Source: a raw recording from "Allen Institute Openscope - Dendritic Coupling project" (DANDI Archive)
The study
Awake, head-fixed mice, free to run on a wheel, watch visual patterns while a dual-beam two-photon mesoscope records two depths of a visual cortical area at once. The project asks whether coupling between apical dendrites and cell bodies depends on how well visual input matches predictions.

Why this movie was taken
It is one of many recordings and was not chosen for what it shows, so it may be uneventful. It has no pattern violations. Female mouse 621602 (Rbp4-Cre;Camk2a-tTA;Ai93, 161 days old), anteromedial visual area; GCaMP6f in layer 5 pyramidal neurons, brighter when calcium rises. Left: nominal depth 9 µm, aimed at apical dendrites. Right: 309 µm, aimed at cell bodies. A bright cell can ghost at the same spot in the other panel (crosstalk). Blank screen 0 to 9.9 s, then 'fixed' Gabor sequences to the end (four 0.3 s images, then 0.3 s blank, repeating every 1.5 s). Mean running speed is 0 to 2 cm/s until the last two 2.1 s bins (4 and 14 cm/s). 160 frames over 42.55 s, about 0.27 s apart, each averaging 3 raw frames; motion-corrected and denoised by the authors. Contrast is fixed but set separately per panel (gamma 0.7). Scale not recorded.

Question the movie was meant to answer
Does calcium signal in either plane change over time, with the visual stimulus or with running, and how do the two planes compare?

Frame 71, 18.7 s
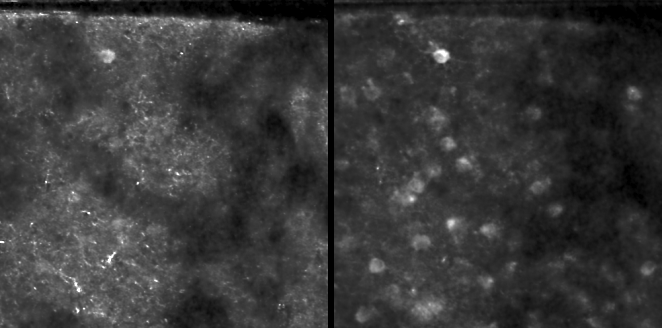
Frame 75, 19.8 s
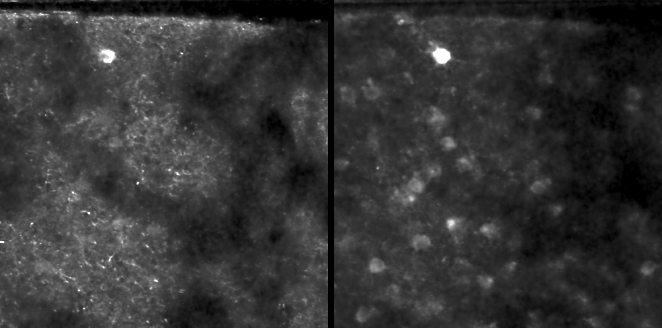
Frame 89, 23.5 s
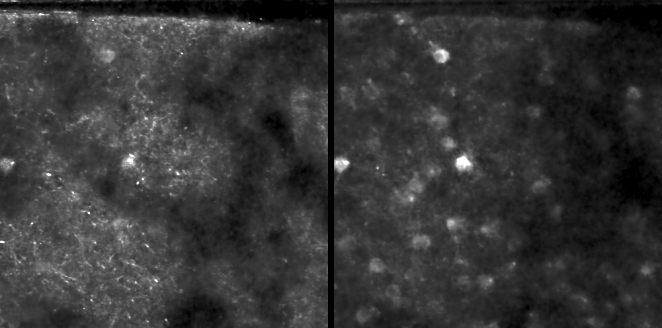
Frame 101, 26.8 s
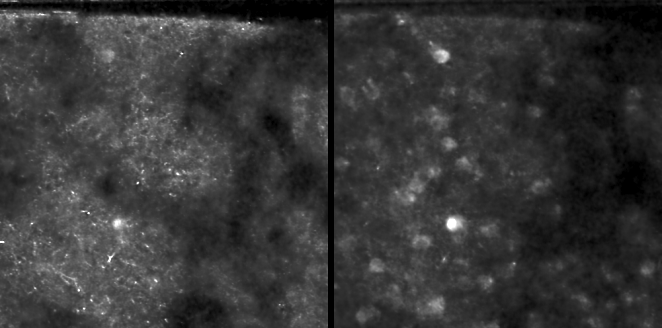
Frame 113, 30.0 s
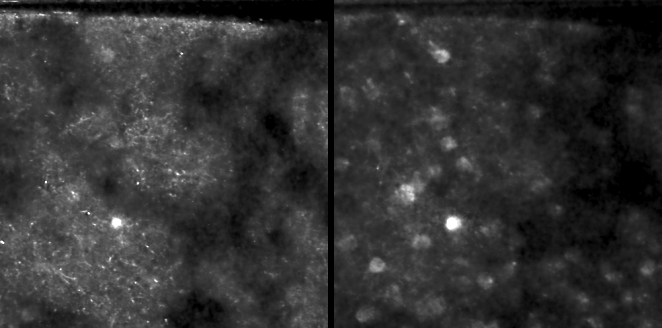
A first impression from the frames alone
Three separate superficial process groups each flare again with the same deep cell or patch. Seen: the fork flares at 18.7 and 26.8 s with the diffuse deep patch. A short process flares at 31.6 and 40.7 s with the edge neuron's bursts. A third group flares at 38.0 and 41.2 s with a ring-like soma close beneath. The superficial shapes do not match the deep ones, so a simple ghost does not explain them. In the fork and third-group events the deep signal outlasts the thin processes, as expected when a soma clears calcium more slowly than thin branches. Inference: these may be tuft and soma of the same neurons. Each pairing rests on two events, the third soma rose about half a second before its processes the first time, and a deep soma at or beside the patch also brightened at 38.3 s without the fork.

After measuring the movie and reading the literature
Surface dendrite follows one deep cell's strongest bursts
In one awake mouse, a short dendrite piece near the brain surface lit up in 3 of 3 strong bursts, and in none of the weaker ones, of one cell body about 300 micrometres below, over two clips three days apart; a second pairing is likely and a third is doubtful.

Layer 5 neurons send an apical tuft to the brain surface. The first reader proposed that three superficial process groups each flare with one deep cell and may be its tuft. No dendrite could be traced, which is the decisive test, so identity remains inferred.

The flares are real. Spots lit at each group's first event relit at its second: 5 of 5 for the fork, 3 of 5 for the third group, 1 of 3 for the short process. The panels leak into each other both ways, but the leak keeps position and the claimed pairs are displaced.

The short process and edge neuron are the strongest pair. In the main movie this neuron is best of 75 deep ROIs and 0 of 136 time shifts do as well. Over two clips three days apart, 3 of 3 process events fall on 3 of 3 large bursts, and 0 of 5 smaller soma events carry a detectable process response. On day 3 the predicted site beats 99.8% of random sites. Against this, some deep ROI matches as well in 16% of day-3 time shifts, and a general relit-spot screen gave this neuron only p=0.068. Soma peaks are clipped at 83-91% in the main movie, so threshold and graded attenuation cannot be told apart.

The fork's deep patch is two cells. A diffuse source follows the fork in 2 of 2 events (null 0.7%); a compact neighbour alone causes the 38.3 s brightening that looked like a contradiction. Source and fork are silent in the second clip, so this was not retested.

The third pairing is weak. In 11.7% of shifts some deep cell fits as well, the soma fires at f122 and f137 without the group, and it fires strongly on day 3 without it, although focus may differ.

Deep signals outlast the process in the short pair and one of two fork events by half-decay; clipping exaggerates the first.

This is not shown to be general: screens found 1 of 12 somata in this movie at uncorrected p<=0.05, and not this one.

The behaviour is expected. Francioni et al. (PMC6974354) showed in traced V1 layer 5 neurons that tuft events accompany somatic ones and that about 40% of somatic events attenuate before the tuft. What remains is an untraced AM example seen again three days later. The dataset record reports no such result, and no paper on this dandiset was found.

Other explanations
1. Same-position crosstalk: explains round ghosts above and the fork's spot below, not displaced pairs; about 3% for the short pair.
2. Different neurons firing together: needs tracing, not excluded; about 20% for the short pair, 35% for the fork, 40% for the third.
3. Chance among many deep cells: in the main movie 0 of 136 shifts for short, 0.7% for fork, 11.7% for third; about 40% for the third.
4. Motion or focus: in-plane shifts at most 0.3 px, but similarity to frames 21-80 falls to about 0.80 late in the clip, which may affect late events; it would not give brief one-spot flares locked to one cell.
5. Common drive by stimulus or running: too few events to test; the day-3 event fell during running, f119 did not (metadata).

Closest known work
PMC6974354 (opened; Francioni et al. 2019): nearest. Same: tuft events coincide with somatic ones, somatic signals are slower, about 40% of somatic events attenuate before the tuft depending on amplitude, and only 1.4% of tuft events lack a somatic one. Differs: V1, sparse labelling with tracing, 170 µm pairs, mostly GCaMP6s. What is left as new is only an untraced example in AM with dense labelling, seen again after three days. It cites Beaulieu-Laroche et al. 2019, trunk-soma correlation with GCaMP6f (not opened; not found).
PMC10192216 (passages opened): matches ROIs across days; the passages read show no pairing across planes.
PMC10860604 (abstract only): somata and distal apical dendrites over days.
PMC12121936 (abstract only): pipeline for grouping ROIs of one neuron.

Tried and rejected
General screens do not extend the claim. Same-soma event maps had median correlation 0.000 in the main movie and rec_15983515 (its rank-test p values rest on near-zero values and ties, and are not used; it stopped on an error at the fourth movie). Rerun by relit spots: at p<=0.05 uncorrected, 1 of 12 somata in the main movie, 1 of 17 in rec_15983515, 0 of 8 in rec_15983612, 1 of 11 in rec_15984340, 3 of 4 in rec_15984502. The edge neuron reached only p=0.068 there, and the 1 of 12 is another cell, (298,91). Two of the three hits in rec_15984502 share the same two frames (f87-88, f108), so are not independent and may reflect motion in a running mouse or common activity. Stimulus phase was not tested. Shift nulls ignore slow non-stationarity.
Processing: averaging 3 raw frames (0.27 s) hides onset order and the clip is about 1% of the session; the authors' denoising may smear time. Display clipping can exaggerate slow somatic decay and hides burst size. None would place a flare 36 px away locked to one cell, in two clips.

